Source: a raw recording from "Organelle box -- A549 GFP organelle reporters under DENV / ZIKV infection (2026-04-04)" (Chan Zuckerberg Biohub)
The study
Live A549 human lung adenocarcinoma cells, each well carrying one GFP-tagged organelle marker, were imaged in 3D every 6 h on a spinning-disk confocal, uninfected or infected with Dengue or Zika virus. The collection allows organelles and cell shape to be compared across these conditions.

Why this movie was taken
It is one of 18 uninfected control fields for the GOLGA2 line (wells B1 and B4; this one is B4) and was not chosen for what it shows. Left: GFP-tagged GOLGA2, a Golgi apparatus marker, in grey, as a maximum projection that may not span the full cell depth; gamma 0.7, fixed contrast, brightest parts can saturate. Right: label-free phase of the same field, a single plane, reconstructed from brightfield. Scale 0.352 µm per pixel. Five frames, at 0, 6, 12, 18 and 24 h after the first; filming began a few hours after virus was added to the infected wells, with no exact time or dose given. No virus was added here. Cells can move, divide or detach unseen between frames. Bleaching, drift and focus are uncorrected. Predicted nucleus and membrane channels are not shown.

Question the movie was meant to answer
Without virus, do the Golgi marker's distribution and brightness, and the cells' number, shape and position, change or stay the same over 24 h?

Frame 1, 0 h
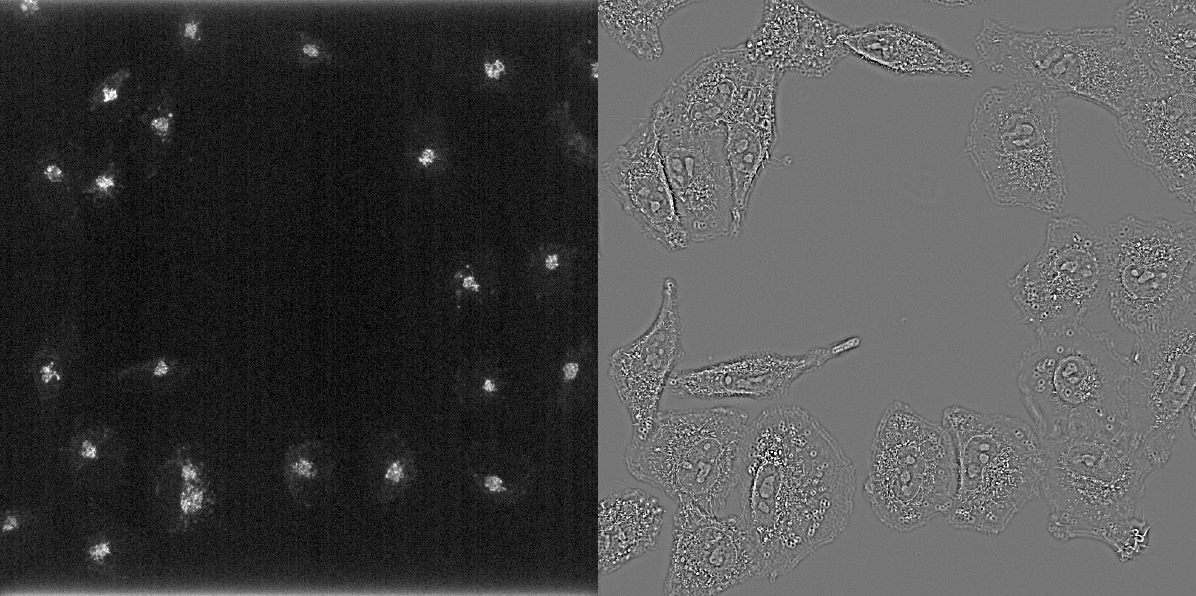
These A549 cells, a lung adenocarcinoma line, carry GFP on GOLGA2 (GM130), a matrix protein on the cis face of the Golgi. There it helps tether vesicles arriving from the ER and, with GRASP65, helps hold stacks together as a ribbon. In other mammalian cells, dynein gathers that ribbon along microtubules beside the centrosome, and mitotic kinases take it apart at each division. Dengue and Zika virions mature through the Golgi, so this virus-free field tests how much Golgi and cell shape vary on their own.

The population is sparse and in interphase: flat, spread cells with intact nuclei and nucleoli form loose islands around a large cell-free area, with no clearly rounded mitotic cell. Most cells hold one compact, juxtanuclear Golgi, whose granular texture and short arms fit a folded ribbon. A broad cell in the lower island has a two-lobed Golgi with scattered fragments, covering about three and a half times the typical area. Polyploidy or a failed division could enlarge a Golgi, but this cell shows a single nucleus no larger in outline than its neighbours', so the cause is open. The faint haze around many Golgi probably reflects a cytosolic pool or peripheral Golgi elements. Two neighbouring cells just above that island are drawn out into tapered processes, suggesting polarised or migrating cells with room to move.

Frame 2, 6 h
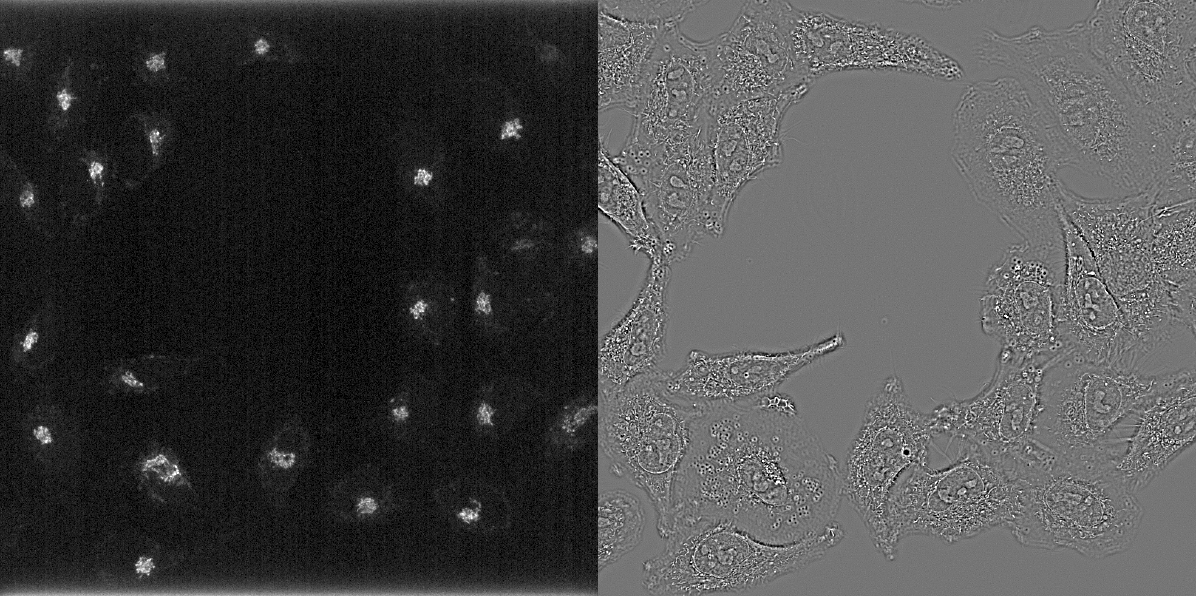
The cells are crawling and reshaping while keeping their Golgi gathered beside the nucleus. A shared leftward stage drift of about 6 µm accounts for the apparent advance of the upper right flank, but displacements differ from cell to cell beyond that. The lower right flank has truly advanced into the cell-free area, and a cell just behind that flank is now a narrow spindle. The formerly blunt pair in the lower island has become angular and tapered, and only part of their shared border still touches. Actin protrusion and contractility with adhesion turnover are the probable drivers, and the gap remains open.

The broad cell's two Golgi lobes and scattered fragments have rearranged into one open, ring-like ribbon lying over one edge of its nucleus, while the cell remains single and spread. Microtubule-based gathering and lateral fusion of stacks would explain this, though a changed viewing angle could contribute. Elsewhere, GOLGA2 stays compact and similarly bright, suggesting that migration alone does not disperse the Golgi. No rounded mitotic cell is evident, but a division between frames could be missed.

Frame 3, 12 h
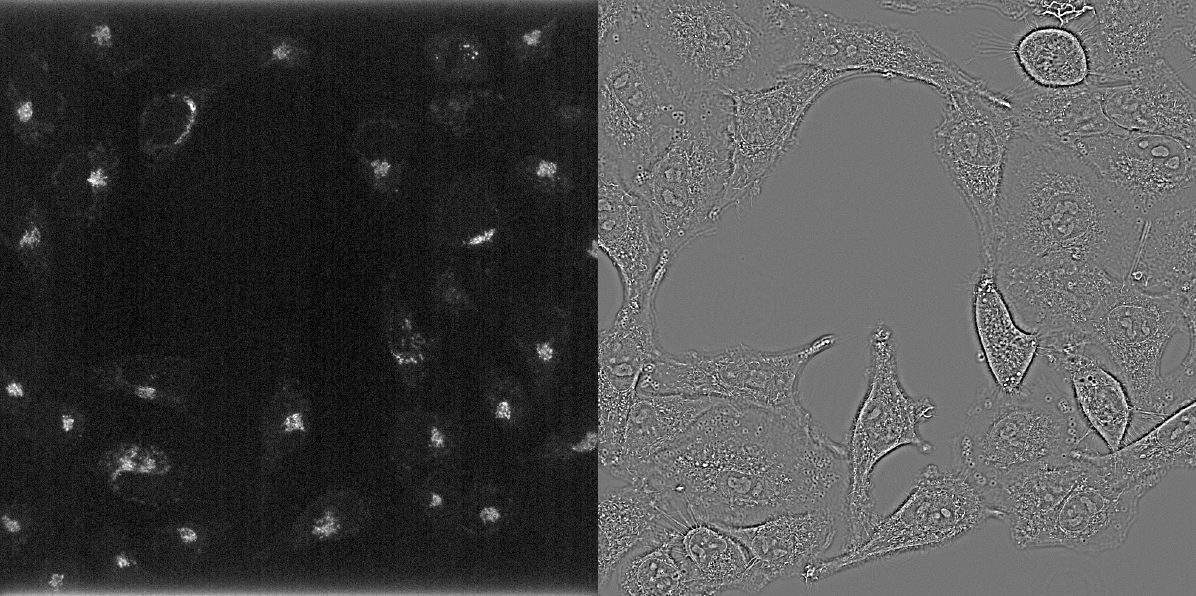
One cell near the upper right appears to have entered mitosis, the clearest candidate in this field so far. It has rounded up, leaving fine retraction fibres, and its GOLGA2 is a diffuse haze with a few puncta. This matches mitotic Golgi disassembly, in which CDK1 and Plk1 phosphorylate matrix proteins in other mammalian cells. Detachment could also round a cell, and no chromosomes are visible to settle it. In the lower left, two adjoining thick-edged cells with intact nuclei, each with a small Golgi, now lie about where one elongated cell lay at 6 h. They could be daughters re-spreading after division, or cells that crawled in from outside. Distinct Golgi in the field have risen from about 23 to 28.

Interphase Golgi also vary more now. A narrowed, thickened cell beside the gap has a scattered ribbon, perhaps because it is preparing to divide, re-spreading after division or stressed. A similarly contracted neighbour keeps a compact Golgi, so contraction alone need not scatter it. In the upper left, one ribbon lies as an arc around the nucleus, while the broad cell's open ring has become a patchy cluster along its nucleus.

Cells from both sides now touch across the top of the gap, probably through continued migration.

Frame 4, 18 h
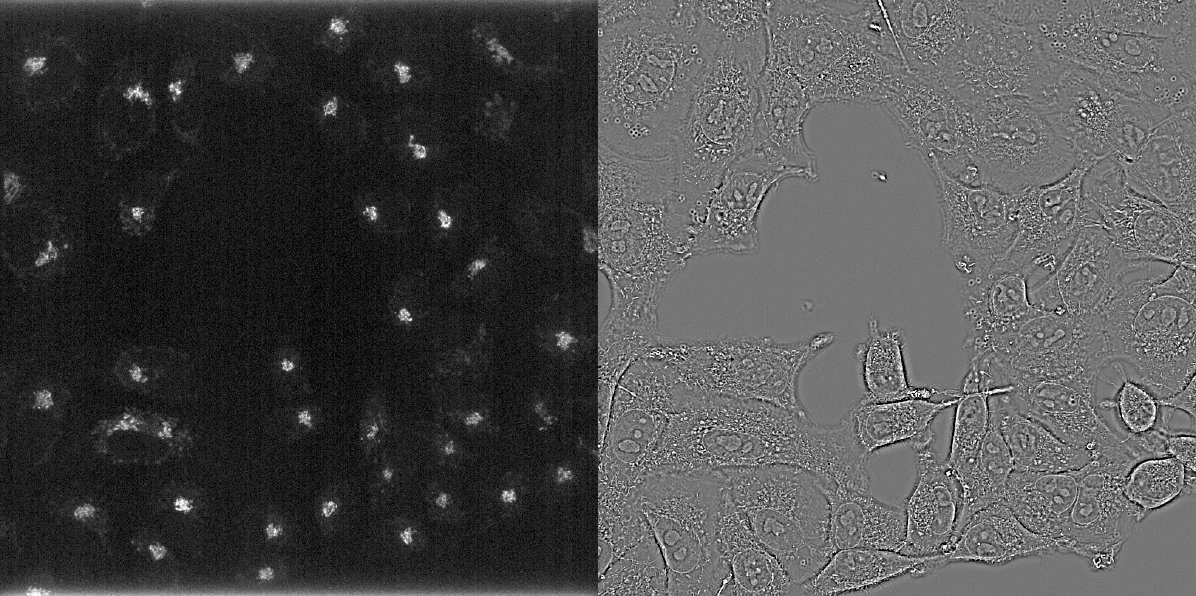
The population has grown and is closing its gap. Cells have advanced from both flanks, so the opening loses about 30% of its area since 12 h, which uniform stage drift cannot explain. Distinct Golgi in the field rise from about 28 to 39, through division, entry of cells from outside, or both.

The best candidate division is the tapered cell that stood at the gap's lower edge. Two smaller, compact cells now lie there, each with its own Golgi carrying roughly half the GOLGA2 signal of the single one before. In other mammalian cells, dispersed Golgi is shared between daughters and regathered after mitosis; that course was missed here. The rounded cell near the upper right is gone and flat cells fill that area, fitting mitotic exit, though its daughters cannot be identified. Near the lower right edge, two other cells have contracted and thickened. One holds dim, scattered GOLGA2 and the other a compact Golgi, so they are either near division or only loosely attached.

The broad cell stays undivided, with two GOLGA2 clusters along one side of its single nucleus and fragments encircling it. The nucleus is no larger in outline than its neighbours'. This layout extends the patchy cluster seen at 12 h rather than restoring the small open ring of 6 h. Most other Golgi remain compact and similarly bright.

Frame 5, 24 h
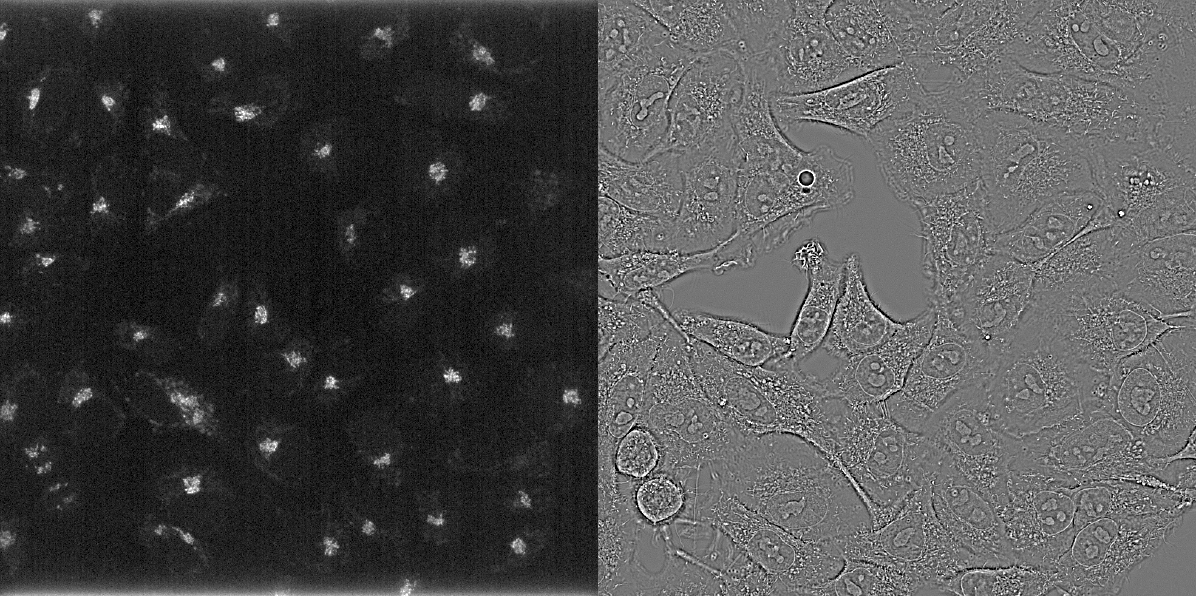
A division has probably just finished in the lower left: two nearly equal, rounded cells sit side by side where only flat cells lay before, making this the movie's strongest evidence for proliferation. Each holds GOLGA2 in about two separate patches, rather than one compact ribbon. In other mammalian cells, Golgi reforms in telophase as two ribbons in each daughter, a larger one by the centrosome and a smaller one near the midbody, which later fuse [PMC4679863]. In one of these cells the smaller patch does face its neighbour. Two cells detaching together could also round up, but their matched size and similar Golgi favour division.

The gap has nearly closed, losing about three quarters of its area since 18 h as cells at its edges advance. A leading cell on its left flank spreads a thin lamella into it, with a stretched GOLGA2 ribbon on the gap-facing side of its nucleus, probably reflecting polarised migration. The broad cell, recognisable by the only Golgi of that size, has elongated. Its GOLGA2 now forms one patchy mass mostly at one side of its nucleus, so its layout keeps remodelling.

Over 24 h, uninfected cells became more numerous and crowded, while most Golgi stayed compact, juxtanuclear and similarly bright for their area. The typical Golgi became smaller, perhaps partly through recent divisions.

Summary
GOLGA2 marks the cis-Golgi, a ribbon that other mammalian cells gather with microtubules and dynein and dismantle at mitosis. At 0 h, sparse, spread A549 cells mostly held one compact Golgi beside the nucleus, and they kept it as they crawled and reshaped by 6 h. At 12 h a cell rounded up with dispersed GOLGA2, probably in mitosis, two compact cells with small Golgi lay about where one had been, and cells met across the top of the gap. By 18 h one tapered cell had been replaced by two small cells, each with roughly half its Golgi signal. At 24 h a rounded pair with patchy GOLGA2 had probably just divided, and the gap had nearly closed. Its narrowing probably combines migration, with cells spreading a thin lamella, and crowding by new cells. An unusually broad cell kept an oversized Golgi that rearranged from two lobes to an open ring, then to patchy clusters along and around its nucleus.

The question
The movie answers it partly. Marker distribution is stable across the population: in all five frames, most cells hold one compact juxtanuclear Golgi. Individual Golgi change, as arcs and scattered ribbons at 12 h and patchy forms at 24 h show. GOLGA2 signal per unit Golgi area barely changes, but the typical Golgi shrinks from about 42 to 30 µm², so signal per Golgi falls by about 30%. Recent divisions may contribute; saturation, bleaching and focus limit the claim. One other control field, from another well, shows a similar trend and one from this well does not, so it is not a fixed feature of uninfected cells. Cells do not stay the same: distinct Golgi rise from roughly two dozen at 0 h to about 45 at 24 h, cell-free area falls from about 40% of the field to 5%, and cells move, narrow, spread and crowd. Both other control fields also fill in. Division and entry from outside cannot be separated. Stage drift and six-hour gaps limit tracking, and one field cannot represent all controls.

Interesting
1. The broad cell has an oversized Golgi that remodels (0–24 h). In another field of this well, a cell with two nuclei also has an oversized Golgi, so failed division can accompany one. The broad cell shows only one nucleus of ordinary outline, which does not support that cause but cannot exclude extra DNA. I am confident of the layout changes, but not of the cause. DNA and centrosome labels with 10-minute imaging would test it.

2. A few cells, mainly on the right flank, show faint, diffuse GOLGA2 in most frames. They may express little tagged protein or have a dispersed Golgi. A control field from another well contains such cells too. The dimness is fairly clear, but whether it is the same cell is uncertain. Antibody staining for total GOLGA2 and a second Golgi marker would separate these options.

3. The rounded pair at 24 h has patchy GOLGA2, and one cell carries roughly half the other's signal or less. This could reflect unequal inheritance or different progress in Golgi reassembly; focal height is another explanation. I am moderately sure they are sisters, but unsure of the cause of the inequality. Full-depth imaging every few minutes with a chromosome marker, measuring summed GOLGA2 per daughter, would test it.

